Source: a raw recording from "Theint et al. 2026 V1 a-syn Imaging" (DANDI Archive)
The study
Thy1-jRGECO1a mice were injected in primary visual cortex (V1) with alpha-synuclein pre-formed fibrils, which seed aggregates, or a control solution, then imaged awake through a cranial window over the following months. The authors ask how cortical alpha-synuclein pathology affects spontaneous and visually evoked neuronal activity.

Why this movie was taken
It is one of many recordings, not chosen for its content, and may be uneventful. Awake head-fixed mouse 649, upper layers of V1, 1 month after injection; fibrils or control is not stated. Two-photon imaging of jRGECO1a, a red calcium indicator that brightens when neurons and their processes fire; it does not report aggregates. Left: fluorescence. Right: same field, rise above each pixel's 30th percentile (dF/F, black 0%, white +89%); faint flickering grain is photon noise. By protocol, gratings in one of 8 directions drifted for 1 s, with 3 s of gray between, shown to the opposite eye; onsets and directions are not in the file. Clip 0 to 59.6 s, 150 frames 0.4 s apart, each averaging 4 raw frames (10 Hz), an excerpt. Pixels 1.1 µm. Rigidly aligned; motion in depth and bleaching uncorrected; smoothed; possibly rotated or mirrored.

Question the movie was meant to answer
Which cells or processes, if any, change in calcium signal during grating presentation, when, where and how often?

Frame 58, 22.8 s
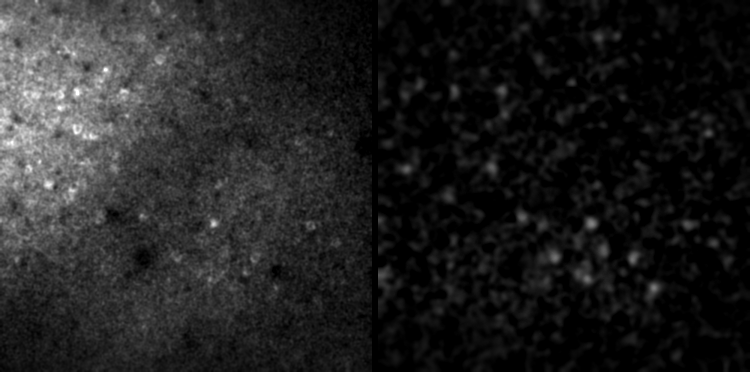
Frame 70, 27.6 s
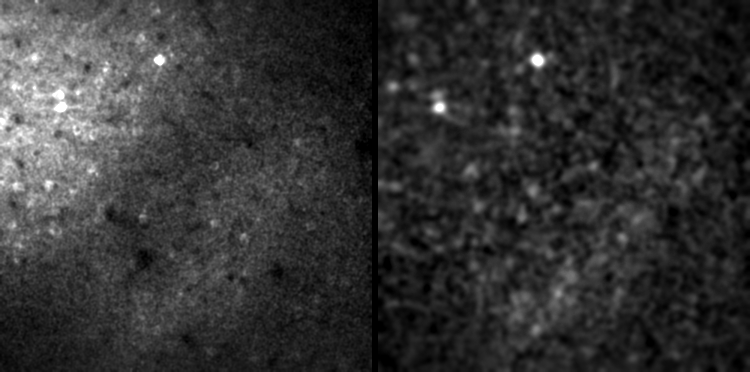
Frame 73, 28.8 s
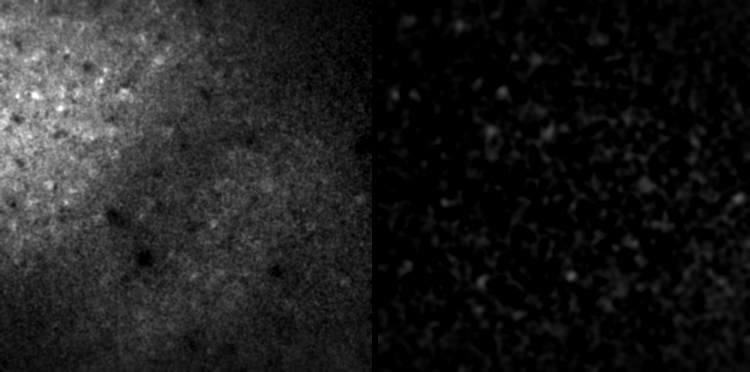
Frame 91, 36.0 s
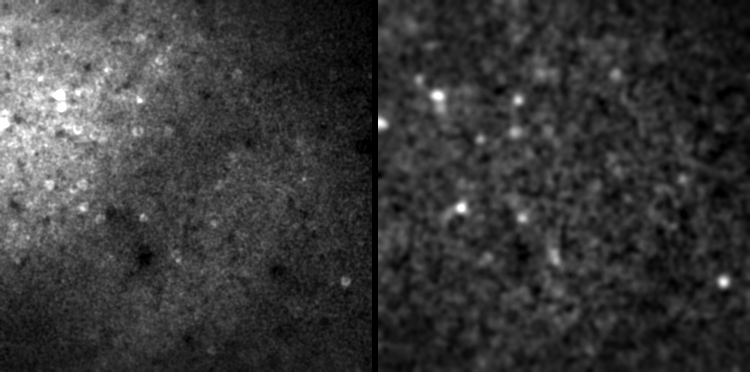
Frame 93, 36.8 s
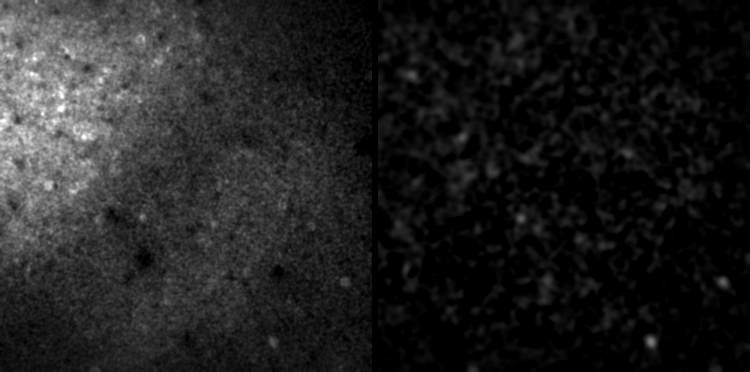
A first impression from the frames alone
A second, weaker site on the dimmer side may follow the repeating cell's rhythm. Near one spot, a rise is visible at 18.4 (faint), 30.4, 34.0, 42.4, 45.6 (faint), 46.4, 50.8 and 54.4 s, all close in phase to the repeating cell's responses. It also rises off phase at 16.8 s and is absent in the 38.8 and 58.4 s frames. The notes name only one neuron that keeps the rhythm. A weak, mostly phase-locked partner far from it would show that reliable drive is not confined to the brighter neuropil. The centre shifts slightly and looks double at 42.4 s, so two neighbours may be alternating, perhaps with different tuning.

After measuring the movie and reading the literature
Two neighbouring spots; one follows the grating rhythm
The flickering spot on the dim side of the image is really two neighbouring small sources about 9 micrometres apart: one brightens every 4 seconds in step with a strong, distant cell, as expected for a response to the moving stripes, while its neighbour shows no clear rhythm of its own in this one-minute clip.

Two limits come first. Grating onsets and directions are not in the file, so visual drive is inferred and tuning is untested; and this is one pair in one 60-s clip.

The first reader saw one weak site on the dim side that mostly followed the repeating cell, and suspected a double. It is double. Peaks fall at two positions 9-10 um apart, event averages give two compact footprints, and at 42.4 s both are lit; raw fluorescence shows the same pair. Their traces are near zero correlated after local filtering but 0.18-0.29 with plain apertures, so they are distinct in place, not proven independent in time. The listed rises at 16.8 (off phase), 30.4, 45.6, 46.4 and 50.8 s belong to the right source, A; 18.4, 34.0 and 54.4 s to the left one, B.

B carries the rhythm. Its best period is 4.0 s, the protocol's interval, at the repeating cell's phase within 0.05 s. Random rotation of each 4-s block gives p of about 1e-5. Its peak falls in the same three of ten bins in 13 of 15 cycles, though only 9 of 15 trials pass 2 s.e. singly. Its share of variance, 0.38, exceeds the best pixel anywhere in 60 rotated maps, 0.28. The lock survives changes of aperture, local subtraction and removal of whole-field brightness. The repeating cell is the positive control (15 of 15); the spontaneous movie reaches only 0.14, and 3 of 4 other grating movies contain locked sites.

A fails the same test (p = 0.076) and is less locked than B (difference 0.30, CI 0.12-0.45). Yet 4 of its 7 events fall near the response phase, and a half-strength lock would be missed about half the time. A may be spontaneous, unreliable or direction-selective.

Could processing make this? Four-frame averaging and smoothing cannot create a 4-s rhythm at one spot beside a flat ring. Smoothing does blur the pair and probably feeds the weak correlation; baseline choice does not matter, since the test used the fluorescence panel. The excerpt limits it to 15 cycles. A stimulus-locked depth shift is unlikely, not excluded.

Reliable drive is thus not confined to the bright neuropil: B shows it; weaker dim-side sites are uncertain. This is ordinary. Mouse V1 neighbours often differ (PMC4974656), a minority respond to gratings, and some types are broadly tuned (PMC8397766; PMC4460767). The source paper could not be read. Nothing here bears on alpha-synuclein.

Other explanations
1. One cell or one moving source (about 0.06). For: the points flank one dark patch, and plain-aperture traces correlate at 0.18-0.29, above filtered random pairs 9 px apart (-0.25 to 0.10; not the same measure). Against: separate footprints, each lit without the other, both lit in frame 107.
2. Chance timing. For B below 0.01: p about 1e-5 and above the whole-map control of 60 rotations. For A it is an adequate account (p = 0.076).
3. Screen light or stimulus-locked depth movement (about 0.03). Against: whole-field brightness has 0.007 of its variance at 4 s, surrounding ring mean 0.03, lock 0.32 after regression. A local depth shift at one tiny site is not excluded.
4. Neuropil leaking into B (about 0.05). Against: lock is stronger with local subtraction (0.38) than without (0.21-0.30).
5. The reader's single partner with occasional off-phase events (about 0.05). Against: the 16.8 s event lies at A.
6. Both visually driven, A more narrowly tuned or less reliable (about 0.35; compatible with the best explanation). For: 4 of 7 A events near phase. Against: phase test p = 0.076. Not decidable without directions; a half-strength lock is missed about half the time. True alternation by tuning is untested.

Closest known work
Nearest, PMC4974656 (opened, passages): mouse V1 tuning is only weakly clustered (length constant 38 um) amid substantial diversity. Same: neighbouring V1 cells can respond differently. Differs: measured tuning, identified cells, no injection. Left as new: only one more unmeasured example.
PMC8397766 (opened, passages): 29% of V1 neurons respond to drifting gratings; GAD2+ cells responsive to gratings mostly broadly tuned. Same: a responsive minority. Differs: logged stimuli.
PMC4460767 (opened, passages): VIP and PV cells broadly tuned in V1. Differs: identified types; B's type is unknown.
PMC5519560 (opened, passages): neuropil responds to gratings more reliably than somata; bears on rival 4.
PMC7018721 (opened, passages): sparse responses to natural images; background.
PMC8643497 (opened): in vivo alpha-synuclein cortical imaging; the words searched hit only its reference list.

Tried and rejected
The first position used for the repeating cell (77,168) was wrong; its trace and correlations in a check are discarded, corrected to (77,129) from a check. My first claim that A and B are uncorrelated did not survive a plain-aperture check (0.18-0.29) and is withdrawn. A 32-s repeat of trial responses, as a fixed order of 8 directions would give: lag-8 correlations -0.29 (B), -0.03 (repeating cell), -0.16 (A), 7 pairs; no evidence. Shared trial strength between B and the repeating cell: 0.23, and 0.12 after removing the mean cycle; so a common rhythm, no private link shown. B is not the only dim-side locked site: (146,216) at 3.6 s, (179,255) and (121,203) near 2.3 s, shares 0.19-0.23, but that range overlaps the whole-map chance maximum (95th percentile 0.20, maximum 0.28) and a 4.8-s control of 0.21 in the spontaneous movie, so these weaker sites are uncertain. Matching the field across the same mouse's movies failed.

